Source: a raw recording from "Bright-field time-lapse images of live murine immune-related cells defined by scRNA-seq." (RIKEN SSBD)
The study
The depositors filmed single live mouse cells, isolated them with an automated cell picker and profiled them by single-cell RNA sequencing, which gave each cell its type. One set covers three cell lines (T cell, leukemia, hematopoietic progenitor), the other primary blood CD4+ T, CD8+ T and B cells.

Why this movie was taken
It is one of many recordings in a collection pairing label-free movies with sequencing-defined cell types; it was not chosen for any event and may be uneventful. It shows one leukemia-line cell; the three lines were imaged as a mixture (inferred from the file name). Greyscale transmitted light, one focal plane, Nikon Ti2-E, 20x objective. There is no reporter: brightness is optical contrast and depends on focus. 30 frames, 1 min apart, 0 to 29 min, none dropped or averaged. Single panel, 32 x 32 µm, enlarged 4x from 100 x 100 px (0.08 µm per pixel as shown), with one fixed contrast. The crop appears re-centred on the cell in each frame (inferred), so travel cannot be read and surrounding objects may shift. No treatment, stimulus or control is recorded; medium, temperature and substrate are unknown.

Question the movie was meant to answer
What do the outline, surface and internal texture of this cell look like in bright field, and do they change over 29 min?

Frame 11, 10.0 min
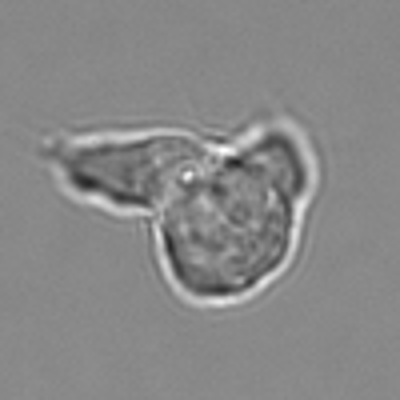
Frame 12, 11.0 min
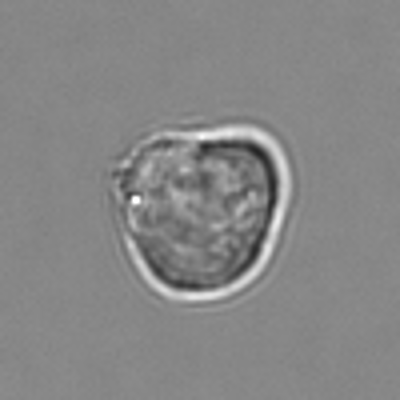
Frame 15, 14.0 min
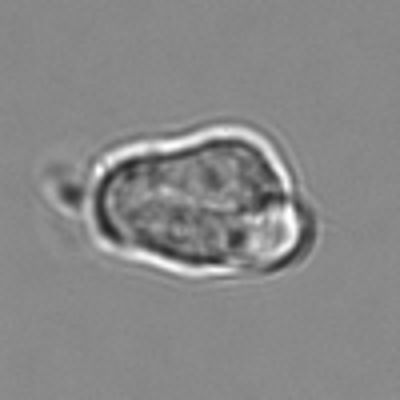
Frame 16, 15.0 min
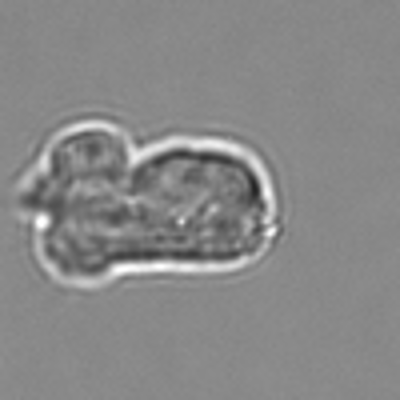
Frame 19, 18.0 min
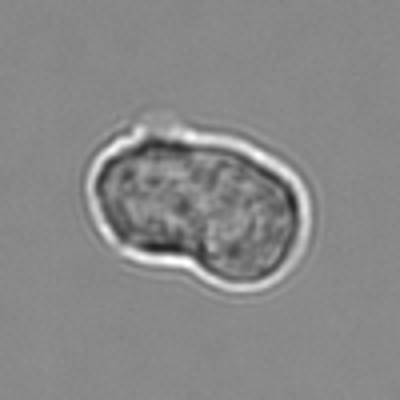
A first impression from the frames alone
The inclusion passes from the front side to the rear along one flank, then stays there. Seen: the likely inclusion lies at the base of the fold or process at 9-10 min and near the protruding edge at 11 min. It lies lower on the same flank at 12-13 min, past the middle at 15 min, and in the rear lobe from 16 to 23 min. It follows a one-way path along one side and is then kept at the rear through several front collapses. Its arrival coincides with the strongest elongation. Inference: retrograde cortical flow, sorting of an organelle into a uropod, or the cell advancing past an inclusion that stays nearly still on the substrate would all fit. Established: migrating leukocytes can gather lysosomes and other organelles at the rear. The inclusion's arrival could therefore report when a true front-rear axis forms.

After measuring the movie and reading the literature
Cell moves past a granule, leaving it behind
In one crawling mouse leukemia cell, a bright granule came to lie at the back mainly because, over about four minutes, the cell pushed a new front forward while the granule and the cell body around it hardly moved.

This is one event in one cell. Three tests it needs cannot be run here: a focal stack for identity, an organelle label, and beads on the dish.

A motile mouse leukemia cell carries a compact refractile inclusion, read first as passing from front to rear along one flank and staying there. The pixels bear this out in part. It is the strongest or second-strongest internal spot in twelve frames between 4 and 21 min, has no clear candidate at 8, 14 and 18 min, and is weak at 22 and unsupported at 23 min. On the up-left axis it falls from 0.5-0.8 of the cell length at 9-13 min to 0.21-0.26 at 17-21 min. It is not one-way over the movie: at 4-5 min, with the front elsewhere, it already lay behind the middle.

The crop follows the cell, which makes a still object seem to move rearward. The faint background pattern lets that be undone. Between 13 and 17 min the inclusion moved 1.5 um and the centroid 8.1 um, and it moved only 0.3 um relative to the rounded body that held it. Net rearward movement was absent for every axis from 120 to 180 degrees. The cell built a new front ahead of a nearly still rear body. This favours the reader's third option, the cell advancing past the inclusion. Flow that exactly balances advance would look the same.

Several measurements limit this. The window was chosen afterwards and ends at peak extension. Across 23 overlapping windows of 3-5 min the inclusion moved less than the centroid in only 16. At 10-13 min it truly moved, 7.1 um, mostly sideways, against 2.4 um for the centroid. Internal texture gives little rotation over f10-13 but is uninformative for f13-14, so roll may contribute. The pattern may lie on the camera, which would let stage error in.

The link with elongation is weak: aspect ratio peaks at 1.98 at 17 min, but a lengthening front lowers the rear fraction by geometry.

None of five other movies, all frames viewed, shows the passage; one leukemia cell holds granules opposite its front by eye, not confirmed by measurement. The record mentions none of this and no paper was found. Rear accumulation of endo-lysosomes in T cells and dendritic cells is known; calling this inclusion a lysosome would be inference.

Seen: rear placement, and a nearly still inclusion during one extension. Untested: organelle identity, cause of the sideways step, and any role in polarity. It is ordinary, and no wider claim than this cell is made.

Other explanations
(1) Rearward cortical flow or sorting to a uropod, about 0.17. For: established for lysosomes; a true 7.1 um step at 10-13 min; held at the rear to 21 min. Against: no net rearward movement over the background at 13-17 min. Flow that balances forward motion would look the same, so it is not excluded.
(2) Whole-cell rotation or roll, about 0.13. For: the inclusion swings about 50 degrees round the core over f11-13 and 80 degrees over f11-14. Against: texture in f10-13 fits best at 0, -12 and 6 degrees (r 0.43-0.48; unrelated frames 0.31-0.37); a 30-degree control was recovered, but on a rotated copy of the same frame, an easy case. F13-15 is at null level, so roll is untested there.
(3) Different granules or a focus effect, about 0.15. For: missing in f9, 15, 19, other specks in f18, inverted contrast. Against: one spot usually dominates; steps between accepted detections are 1.0-3.9 um; f14, 16, 17, 18 agree within about 0.7 um SD per axis. A focal stack is needed.

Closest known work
Nearest, opened at passages: PMC13503823: endo-lysosomes accumulate at the uropod of CCL19-polarised mouse CD8+ T cells, and chemokine-bearing vesicles keep their position for up to five minutes. Same: vesicles held at the rear of amoeboid leukocytes. Differs: labelled, chemokine-treated T cells confined under agarose. What is left as new here: a description of one unlabelled inclusion's path in cell and background coordinates during one reorientation; no new principle.
PMC8184920 (opened at passages): lysosomes at the rear of migrating dendritic cells, perinuclear when non-polarised; active role in contraction.
PMC8487646 (opened at passages): Rab7b links lysosomes to myosin II at the dendritic-cell rear; mechanism, microchannels.
PMC9179490 (abstract only): centrosome usually behind the nucleus in Dictyostelium.

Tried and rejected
Tip-based axis: fails in f12, 16, 23, where the furthest point was a fibre or the rear. Core as body reference: jumps to the front lobe in f16. Texture rotation: uninformative for f13-16 and f21-22. Other movies' speeds: plate11_21, plate15_3 and plate5_20 gave implausible jumps (up to 69, 25, 17 um), not used. Camera-or-dish test: not decisive. Granularity offset in plate15_3: scattered, did not confirm the visual impression.
Could processing produce it? There is no projection or averaging. Crop re-centring makes the inclusion appear to move rearward when the cell extends, so the apparent travel in the raw movie is partly a cropping effect; background registration removes it. Single-plane sampling can hide or invert the spot (f9, 15, 18, 19) and hides vertical movement.

